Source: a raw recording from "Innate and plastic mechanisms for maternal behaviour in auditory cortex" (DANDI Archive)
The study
Isolated mouse pups emit ultrasonic distress calls, and virgin females can learn to retrieve them while co-housed with a mother and litter. The authors imaged calcium in auditory cortex neurons of female mice during tones, recorded pup calls and calls morphed in tempo, to ask how much sensitivity to calls is innate and how experience and oxytocin shape it.

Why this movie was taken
It is one of many recordings in the collection, not chosen for its content, and may be uneventful. Mouse OXTHALO-19 (C57BL/6) was a virgin imaged in vivo 24 h after her first retrieval. Earlier, during co-housing, slowed calls were played while her oxytocin neurons were inhibited with halorhodopsin. Calls with changed inter-syllable intervals were played during this recording; sound times are not stored. Two-photon imaging of synapsin-driven GCaMP6f in neurons: a cell brightens as calcium rises with firing. One grey panel; about 0.26 s per frame, 59 s excerpt (raw frames 608-841 of 2020). Running mean of 3 frames (0.8 s), light smoothing, fixed contrast, no motion or bleaching correction. Scale not recorded; orientation may be rotated or mirrored.

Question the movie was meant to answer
Do neurons in this field change their calcium signal while morphed pup calls are played, and if so which cells and when?

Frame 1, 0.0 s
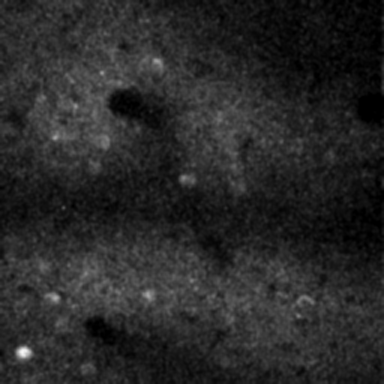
Auditory cortex neurons in a living mouse are mostly at low calcium here, with only a scattered few standing out from a dim mesh of axons and dendrites (neuropil). Cortical excitatory cells receive sound-driven input by way of the thalamus and neighbouring neurons, while local inhibitory cells limit how many fire and for how long. Each burst of spikes opens voltage-gated calcium channels, and GCaMP6f reports the calcium rise within a fraction of a second and its clearance over the following second or so.

One ring-shaped soma with a dark centre shows the sensor in cytoplasm and kept out of the nucleus, as expected of a healthy cell. The brightest soma is filled throughout; it could be firing, or it could be overloaded with sensor that has entered the nucleus, and one frame cannot separate these. Blood vessels carry no sensor, so they probably account for the sharp dark gaps, and larger vessels above for the broad dim bands where neurons would be under-reported.

The calls test whether cells prefer particular syllable timing, which this female may have learned while her oxytocin neurons were silenced. Cortical responses are typically sparse, so I would look for brief brightening in single somata, or a shared rise in neuropil.

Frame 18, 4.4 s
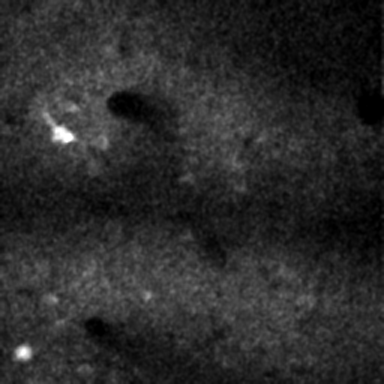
One neuron has just fired, probably a burst of spikes, and the filled soma near the lower vessel brightened at almost the same moment. The first soma, left of the large vessel gap, was only faintly visible through 3.6 s, then rose about 2.5-fold by 4.4 s, along with a process running away from it. Calcium in both compartments fits spikes opening channels in the soma and travelling back into the proximal dendrite, though the process could be an axon. Surrounding neuropil rose by only a few percent, so activity is sparse. Without sound times, it could be a call response or spontaneous firing.

The filled soma had dimmed by about a third from 0 s to 3.8 s before recovering from about 4.1 s, which argues against steady sensor overload. A small tissue shift in the same half second may have helped it reappear, so a shared drive to the two cells is only a possibility.

Several other somata, including the ring-shaped ones, faded gradually as vessel outlines also changed, so a small focus shift probably explains much of that. Such a shift is less likely to explain the first neuron's flash, since cells next to it barely changed.

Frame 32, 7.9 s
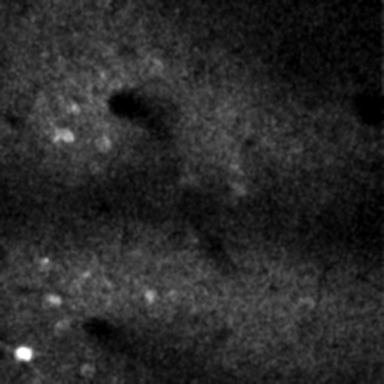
The neuron that fired is now clearing its calcium, while the filled soma near the lower vessel holds a high level. The first soma and its process were brightest around 4.6 to 4.9 s; the process lost half its extra signal in about 1 s, while the soma took over 2 s and was still above its earlier faint level at 7.9 s. A thin process has more membrane per volume, so pumps and exchangers can empty it sooner than the soma, though a small focus change could also hide it. In other cortical recordings GCaMP6f decays within about a second after a few spikes, so this roughly three-second tail suggests a strong burst, or firing that tapered off.

The filled soma kept brightening to about 5 s and then stayed near the limit of the display, so any fluctuation at its centre is hidden. Sustained firing would do this, and so would slow clearance from a cell with sensor in its nucleus.

Several small somata near the lower vessel and a ring-shaped neighbour of the active cell became modestly clearer together by 7.9 s. Returning focus probably explains this better than recruitment, since neuropil did not rise with them.

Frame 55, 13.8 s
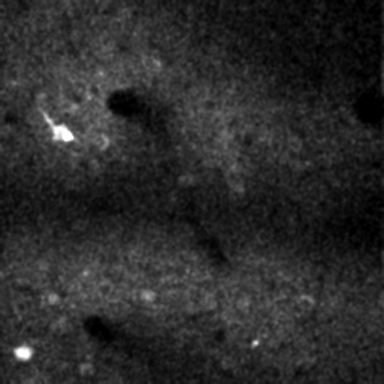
The same neuron has fired a second strong burst, after first clearing its calcium almost completely. Its soma sank through 9 and 10 s to near its faint starting level by about 11.8 s, then lit up between 12.8 and 13.8 s, together with the same process. That repeat makes a chance focus change a poor explanation, since the vessel gaps and the ring-shaped neighbour barely altered. The process brightening with the soma again suits spikes invading a proximal dendrite, though an axon is still possible.

The filled soma near the lower vessel dimmed after about 10.5 s, reached a low near 12.5 s and rose again from 12.8 s, as the first neuron did. This is the second time they have brightened together, which could mean some common input, but two coincidences can arise by chance and small tissue shifts also affect the filled soma.

The two bursts began roughly 9 s apart. A cell driven by a repeated call could do this, but so could one that bursts spontaneously, and two events cannot decide. Surrounding neuropil changed by only a few percent.

A compact spot much smaller than a soma also appeared at 13.8 s, far away beyond the lower vessel. It is probably an active dendrite or axon crossing the plane, and its timing may be coincidental.

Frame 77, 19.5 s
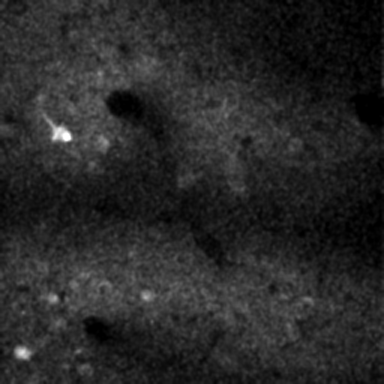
The same neuron has fired a third time, before its calcium had cleared from the second burst. Its soma dimmed through 16.6 s, rose again by 17.7 s and was strong at 18.4 s, while its process faded by 15.6 s and was clear again by 18.4 s. Renewed spiking on top of leftover calcium would produce this. This gap was about 4 to 5 s, roughly half the previous one, so the cell could be answering some calls and missing others, but three bursts cannot exclude irregular spontaneous firing.

The compact spot was nearly gone by 14.8 s, which fits a brief calcium transient in a neurite.

The filled soma near the lower vessel peaked around 14.6 s, then fell by about half by 17.9 s. Much of that fall came while the tissue was steady, so its calcium was probably dropping; this again speaks against steady sensor overload. The low at 17.9 s and the partial rebound by 18.4 s coincide with a small tissue shift, so movement may have shaped both, and the rebound is weak evidence for input shared with the bursting neuron. Neuropil shows no shared rise.

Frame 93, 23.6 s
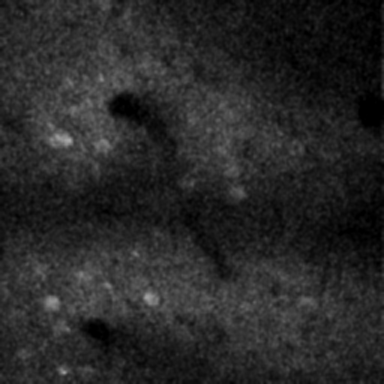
The repeatedly firing neuron has ended its third burst and is clearing calcium, and no neighbour has taken over. Its soma and process stayed bright until about 20.7 s, more than 2 s after the burst was first strong. GCaMP6f normally falls faster than that after a few spikes, so firing probably continued. The process was lost by 21.5 s, while the soma dimmed but remained above its faint resting level at 23.6 s. This repeats the earlier order, in keeping with quicker clearance from a thin process, though tissue movement may have hidden it too.

The filled soma near the lower vessel dimmed sharply at 20.2 s and partly recovered by 20.7 s, then held until about 21.8 s and nearly vanished by 23.6 s. The tissue slid at 20.2 s and again, further, at 23.6 s as other somata looked larger, so movement out of the plane probably explains both lows. It does not explain why the soma was already well below its level before the burst's end, which more likely reflects falling calcium. A small spot appearing nearby at 23.6 s could have moved into focus. Neuropil shows no clear shared rise, so a population response to the calls remains unsupported.

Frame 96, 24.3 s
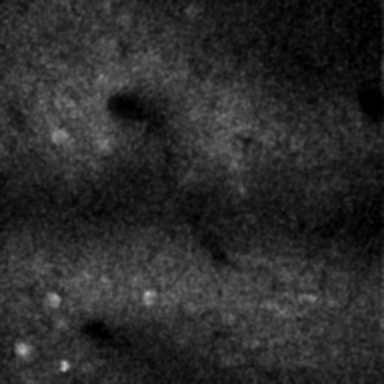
The tissue has moved relative to the imaging plane, and this probably accounts for most of the interval's brightness changes; I see no convincing new burst. The filled soma beside the lower vessel, nearly absent at 23.6 s, is back by 24.1 s, just as the vessel gaps change outline and a soma right of the large vessel gap shrinks to a faint streak. Opposite changes in distant cells within about half a second fit a shift in depth, as when a mouse moves or breathes deeply. The near-vanishing of the filled soma was therefore mostly movement. Its return is only partial, however, leaving it far dimmer than at its brightest, so some real loss of calcium since then is still likely. The small spot near it also brightens, probably because it too has moved into plane.

The repeatedly firing neuron looks dimmer and rounder. Calcium clearance may be continuing, but the plane now cuts it differently, so this step cannot measure its decay. Neuropil shows no clear shared rise, leaving a population response to the calls unsupported.

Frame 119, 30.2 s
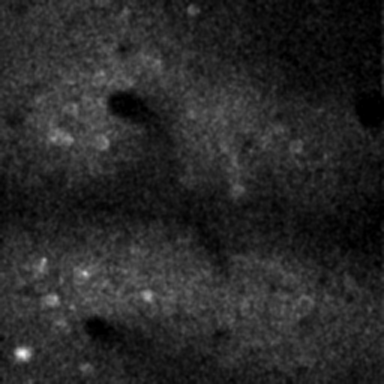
The filled soma near the lower vessel probably fired a sustained burst. It was still moderate at 25.3 s, although ring-shaped somata and the vessel outlines had already largely returned toward their earlier appearance. It then became by far the brightest cell by 26.4 s, stayed so through 29.2 s, and had dimmed by 30.2 s. A plateau of about 3 s would need continued spiking to keep calcium entry ahead of clearance, or slow clearance in a cell with sensor in its nucleus. The rise came without a matching tissue shift, which favours calcium, although small shifts continue and may have hastened the fall.

A compact spot well away from it, on the far side of the nearby small somata, appeared by about 25.9 s, peaked between 27 and 28 s and then weakened, perhaps a neurite calcium transient. The spot beside the filled soma faded by 25.3 s and was then lost, as expected if movement had brought it into plane.

The repeatedly firing neuron brightened modestly from 28.4 to 28.9 s, its process very slightly with it, and faded by 30 s, well short of its earlier bursts; a few spikes would do this. Neuropil shows no clear shared rise, so any call response remains confined to a few cells.

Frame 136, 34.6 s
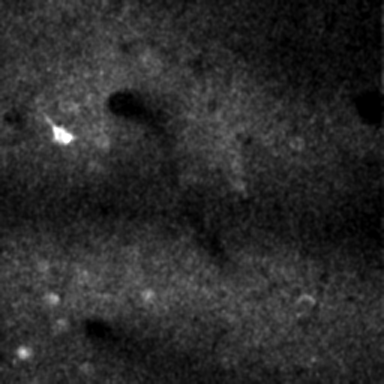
The repeatedly firing neuron has begun a fourth strong burst, and its calcium is climbing in stages. Its soma was still near its modest level at 31.7 s, barely rose by 32.3 s, and was clearly brighter by 33.0 s, with its process reappearing. It changed little by 33.8 s, then reached its strongest level of the interval at 34.6 s. The second rise suggests a fresh volley of spikes adding calcium before the first was cleared. Its ring-shaped neighbour did not brighten, so movement is an unlikely main cause.

This burst came about 15 s after the third began, following gaps of roughly 9 and 4 to 5 s. That irregularity offers no support for a fixed rhythm, though irregularly timed or selectively answered calls remain possible.

The filled soma near the lower vessel dipped at about 30.5 s, recovered by 31.0 to 31.7 s, then dimmed as the other neuron rose. The dip and recovery match a brief tissue shift, so they need not be new firing. The two cells brightened together in the first two bursts but not in this one, so any input they share is not constant. Neuropil changed little, so activity remains sparse.

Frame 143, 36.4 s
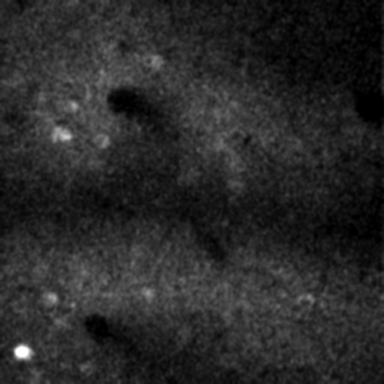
The repeatedly firing neuron has ended its fourth burst and its calcium is falling, while the filled soma near the lower vessel has brightened, perhaps from another sustained burst. The first cell was still strong at 34.8 s, dimmed from about 35.1 s and lost most of its process by 35.8 s, leaving a patchy soma above its resting level. The process again faded before the soma, but this drop was quicker than after earlier bursts. The ring-shaped neighbour and a soma above the large vessel gap became clearer over the same second, so a depth shift probably hastened it.

The filled soma climbed from about 35.3 s, was strong by 35.8 s and was the brightest cell at 36.4 s. The tissue was shifting as it rose and small somata near it dimmed slightly, so movement may contribute much of the change. The opposite change in the two cells has now occurred twice, but they rose together in the first two bursts, so neither inhibition between them nor a fixed shared drive should be inferred. Neuropil shows no clear shared rise.

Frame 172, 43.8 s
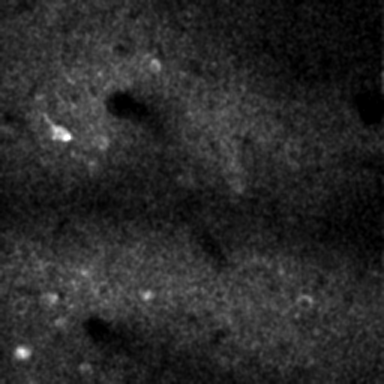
The repeatedly firing neuron has fired a fifth burst after letting its calcium fall. Its soma faded to a weak patch by 38.9 to 41.2 s, rose slightly by 42.5 s, peaked near 43.3 s with its process clear again, and was still the brightest cell at 43.8 s. The soma above the large vessel gap also faded and returned over this period, so a depth shift probably helped reveal the process. The ring-shaped neighbour stayed dim, however, favouring real spiking. This burst came roughly 10 s after the fourth, so the gaps remain irregular and give no evidence of call locking.

The filled soma near the lower vessel stayed bright to about 37.5 s, dipped around 38.5 s, brightened again by 40.5 s, and only then declined. That last decline came while the tissue was nearly steady, so sustained firing was probably waning. It preceded the other cell's burst, another reason not to infer inhibition between them.

Small isolated spots appeared at 39.9 s, one beside the filled soma lasting to 41.2 s, and another elsewhere at 42.5 s. They may be brief neurite calcium transients or neurites moving into plane. Neuropil shows no clear shared rise.

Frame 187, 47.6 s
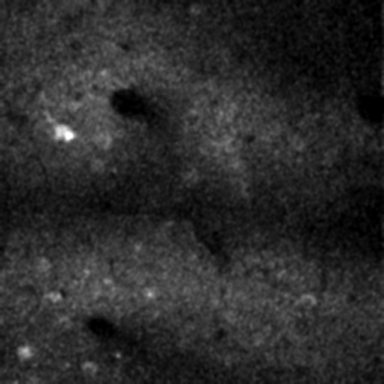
The repeatedly firing neuron has fired again on top of its fifth burst, before its calcium cleared. Its soma dimmed through 45.1 s, jumped by 45.6 s and stayed strong through 46.3 s with its process sharply visible, then eased by 47.6 s. A fresh volley about 2 s after the last would do this. The soma above the large vessel gap vanished by 45.1 s and did not return as this cell brightened, so movement does not simply explain the rise, though it may have deepened the dip.

The process was nearly lost at 47.1 s while the soma was still very bright, then faintly returned at 47.6 s as the soma dimmed. That order suits a depth shift and weakens my earlier argument that thin processes clear calcium first.

The filled soma kept fading until about 46.6 s, then recovered slightly. A compact spot near the lower vessel appeared around 46.3 to 47.1 s and weakened, perhaps a neurite transient. Neuropil shows no clear shared rise, so activity remains sparse and cannot be tied to calls.

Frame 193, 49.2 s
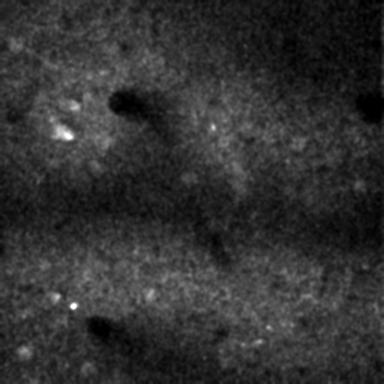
The repeatedly firing neuron has added a little more calcium and then begun clearing it, and the neuropil across the whole field is now starting to brighten. The neuron's soma and process strengthened together from 47.6 to about 48.1 s, as a small extra volley would produce, then the process broke up by 48.6 s and the soma dimmed through 49.2 s. The soma above the large vessel gap reappeared and faded over much the same time, so a depth shift may have shaped both phases.

A neighbouring soma toward that gap emerged from about 48.1 s and stayed clear as the active cell dimmed. It could be firing weakly, or be moving into plane.

A compact spot above the lower vessel appeared at 48.4 s and was among the brightest structures by 48.6 s, while the small soma beside it barely changed. It is probably calcium in a neurite or one entering the plane. By 48.9 s neuropil had risen about 10%, and more by 49.2 s, together with fainter spots and short neurite-like segments in distant places. Many axons and dendrites becoming active at once would do this, as with a change of arousal, a body movement or a sound. The tissue is shifting as well, so a change of depth may contribute.

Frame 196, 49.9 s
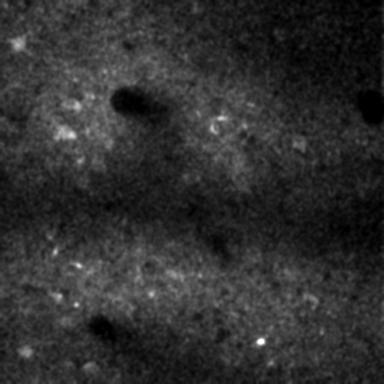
Neuropil brightens across the whole field, probably because many axons and dendrites became active together, while the repeatedly firing neuron dims with no new burst. Neuropil reached nearly 20% above its usual level at about 49.4 s, every part of the field taking part, and was already falling by 49.9 s. The rise spared the small somata beside the lower vessel and the filled soma, so it is not a general change in illumination.

Over the same frames the tissue slid sideways and the large vessel gap lengthened, so a change of depth may account for part of it. In other mice, brief whisker and body twitches, some of them evoked by tones, modulate a subset of auditory cortex neurons (PMC13326863); a movement of that kind could produce both the slide and the calcium, and a call could have triggered it.

Right of the large vessel gap, curved rims of a probable soma replaced a single spot by 49.7 s. A distant soma near the field's edge brightened by 49.4 s, with a thin process faintly traceable toward the vessel. A short neurite-like segment far beyond the lower vessel became a very bright spot by 49.4 s and stayed so. Each could be firing with the neuropil or crossing the plane. The compact spot above the lower vessel shrank and dimmed.

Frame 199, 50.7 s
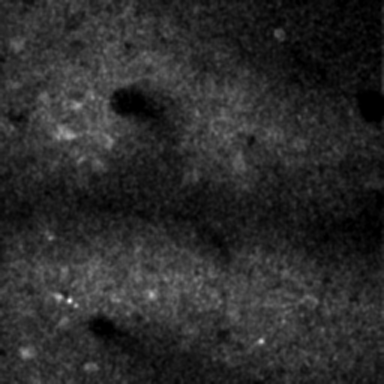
The field-wide brightening is ending, as neuropil falls almost back to its usual level and the cells and neurites that lit with it fade; I see no convincing new burst. The soma rims right of the large vessel gap held until 50.2 s and were largely gone by 50.4 s. Short neurites above the lower vessel, the soma near the field's edge and the very bright spot far beyond the vessel weakened over the same frames. Clearing calcium after a brief shared volley would do this within about a second. The tissue stayed displaced sideways while the neuropil fell, which favours calcium over the slide itself.

A depth change remains possible, because a small round soma emerged in the dim upper region as the others faded, and no single one of these structures can be called a transient with confidence.

Beside the lower vessel, a new bright point joined two existing ones by 50.7 s, probably a beaded axon or dendrite lying in plane, though brief calcium entry is possible. The repeatedly firing neuron stayed patchy and dimmed only slightly.

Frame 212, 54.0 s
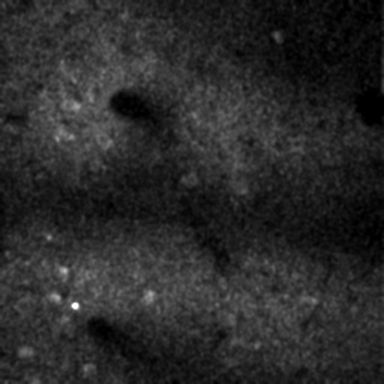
Small compartments are brightening one after another while the repeatedly firing neuron rests. Its soma faded to weak patches, with no new burst and its process no longer traceable, as expected if calcium continued to clear.

Beyond the lower vessel, a short neurite beside a ring-shaped soma brightened from 51.2 s, peaked near 51.7 s and was lost by 53.0 s. The soma beside it changed little, so a local calcium transient is plausible, though a thin neurite can cross the plane with little movement. A small body above the lower vessel then rose gradually, peaked around 53.0 to 53.5 s and dimmed. As it dimmed, a point nearer the vessel reappeared at 53.5 s and became the brightest structure by 54.0 s.

Nearby small somata held fairly steady, favouring calcium entry, but vessel outlines also shifted. The points I took for one beaded neurite changed separately, weakening that reading. Neuropil shows no shared rise.

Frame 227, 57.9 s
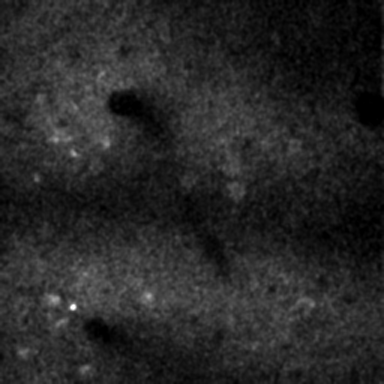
Two neurites near the resting, repeatedly firing neuron probably carried calcium transients, although a depth shift could have produced the same pattern. The one nearer that neuron appeared faintly at 54.8 s and its partner, toward the dim band, by 55.3 s. Both were strong from 55.8 to 56.6 s and fading by 57.3 s. Such shared timing could mean branches of one axon or dendrite, but no connection is visible.

The bright point beside the lower vessel did the reverse, falling from 54.0 s to a minimum at 55.8 s and recovering by 57.3 s. Small somata next to it held steady, so its calcium may truly have dipped and risen. A ring-shaped soma far from it closed into a fuller outline and then opened again, however, which favours movement through the plane.

The repeatedly firing neuron showed no new burst, and neuropil no shared rise. Activity stays sparse, with nothing here that can be tied to the calls.

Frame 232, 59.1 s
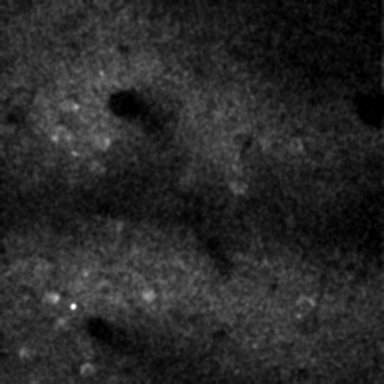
The tissue has probably moved through the imaging plane once more, and no soma shows a convincing new burst. The bright point beside the lower vessel dimmed and stretched sideways by 58.4 s, then was compact and bright again by 58.9 s while the small somata next to it held steady. A slanted neurite crossing the plane would change shape this way, so my earlier suggestion that its calcium truly dipped and rose is weakened. Vessel gaps also changed outline, and two distant somata beyond the lower vessel opened into clearer rings.

The two neurites near the repeatedly firing neuron continued to fade, the one toward the dim band being lost by 58.6 s. Calcium clearance or movement could do this. The repeatedly firing neuron stayed patchy, without its process.

Over this excerpt, that neuron gave the clearest repeated bursts, and the filled soma probably fired sustained ones, although its quicker changes often followed tissue shifts. Neuropil rose together once, around 49 to 50 s, as the tissue also moved. Without sound times, none of these events can be called a call response.

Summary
Auditory cortex neurons receive sound-driven input through thalamus and neighbouring cells, while inhibition usually keeps firing sparse. Spikes open calcium channels; GCaMP6f reports the calcium rise and its slower clearance. Here, one neuron repeatedly burst, lighting soma and process together around 4.4, 13.8 and 18.4–20.7 s, again at 33–34.6 s, then at 43.3 s with further volleys near 45.6 and 48.1 s; a smaller rise came at 28.9 s. From about 49 s it subsided to a weak patchy soma. A second, filled soma was high from about 4.6 to 15.5 s with a dip near 12.5 s, again around 26–29 s and 36–41 s, and dim after 45 s. Its quick dips often matched tissue shifts, but the decline after 41 s came while the tissue was nearly steady, which favours a real calcium fall over steady sensor overload. Neuropil changed by only a few percent until about 49 s, when it rose nearly 20% across the whole field and fell back within about 2 s, as the tissue also slid. Depth shifts, clearest at 24.3 s, probably caused many smaller changes.

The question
The movie answers this partly. Calcium convincingly changed in the neuron left of the large vessel gap: it is faint at 0 s, bright with its process at 19.5 s, fading at 36.4 s and patchy at 59.1 s. The filled soma near the lower vessel probably changed too, being bright at 7.9, 13.8 and 36.4 s and much dimmer at 49.9 and 59.1 s. The two brightened together at about 4 and 13 s but not in most later bursts, so this may be chance. Neuropil and several scattered cells and neurites brightened together at 49–50 s; a shared calcium rise is likely, but a depth change may contribute. Most other somata showed no convincing burst, though weak responses could be hidden by movement or averaging. Whether calls caused any change cannot be answered: sound times are missing, burst gaps were irregular, and one excerpt cannot show tempo preference or effects of oxytocin silencing.

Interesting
1. One neuron burst repeatedly while most neighbours stayed quiet. It could be selective for some calls, or intrinsically burst-prone. I am confident of the bursts, not the cause. Aligning them to sound times, with silent trials, would test this; cell-attached recording would count spikes.

2. The filled soma held high calcium for several seconds at a time, longer than a few spikes would explain. It could be a tonically firing interneuron, or a cell whose sensor has entered the nucleus, where calcium signals are often slower. Moderately sure of the calcium change, unsure of the cell type. Interneuron labels, a nuclear marker and fast volume imaging would help.

3. The whole neuropil brightened at 49–50 s as the tissue slid. Brief body twitches, some evoked by sound, modulate a subset of auditory cortex neurons in other mice (PMC13326863), so this could be arousal, a self-generated movement, a call, or partly a depth change. I am confident of the brightening, unsure of its cause. Sound times, video of face and body, and a calcium-independent second label would separate these.

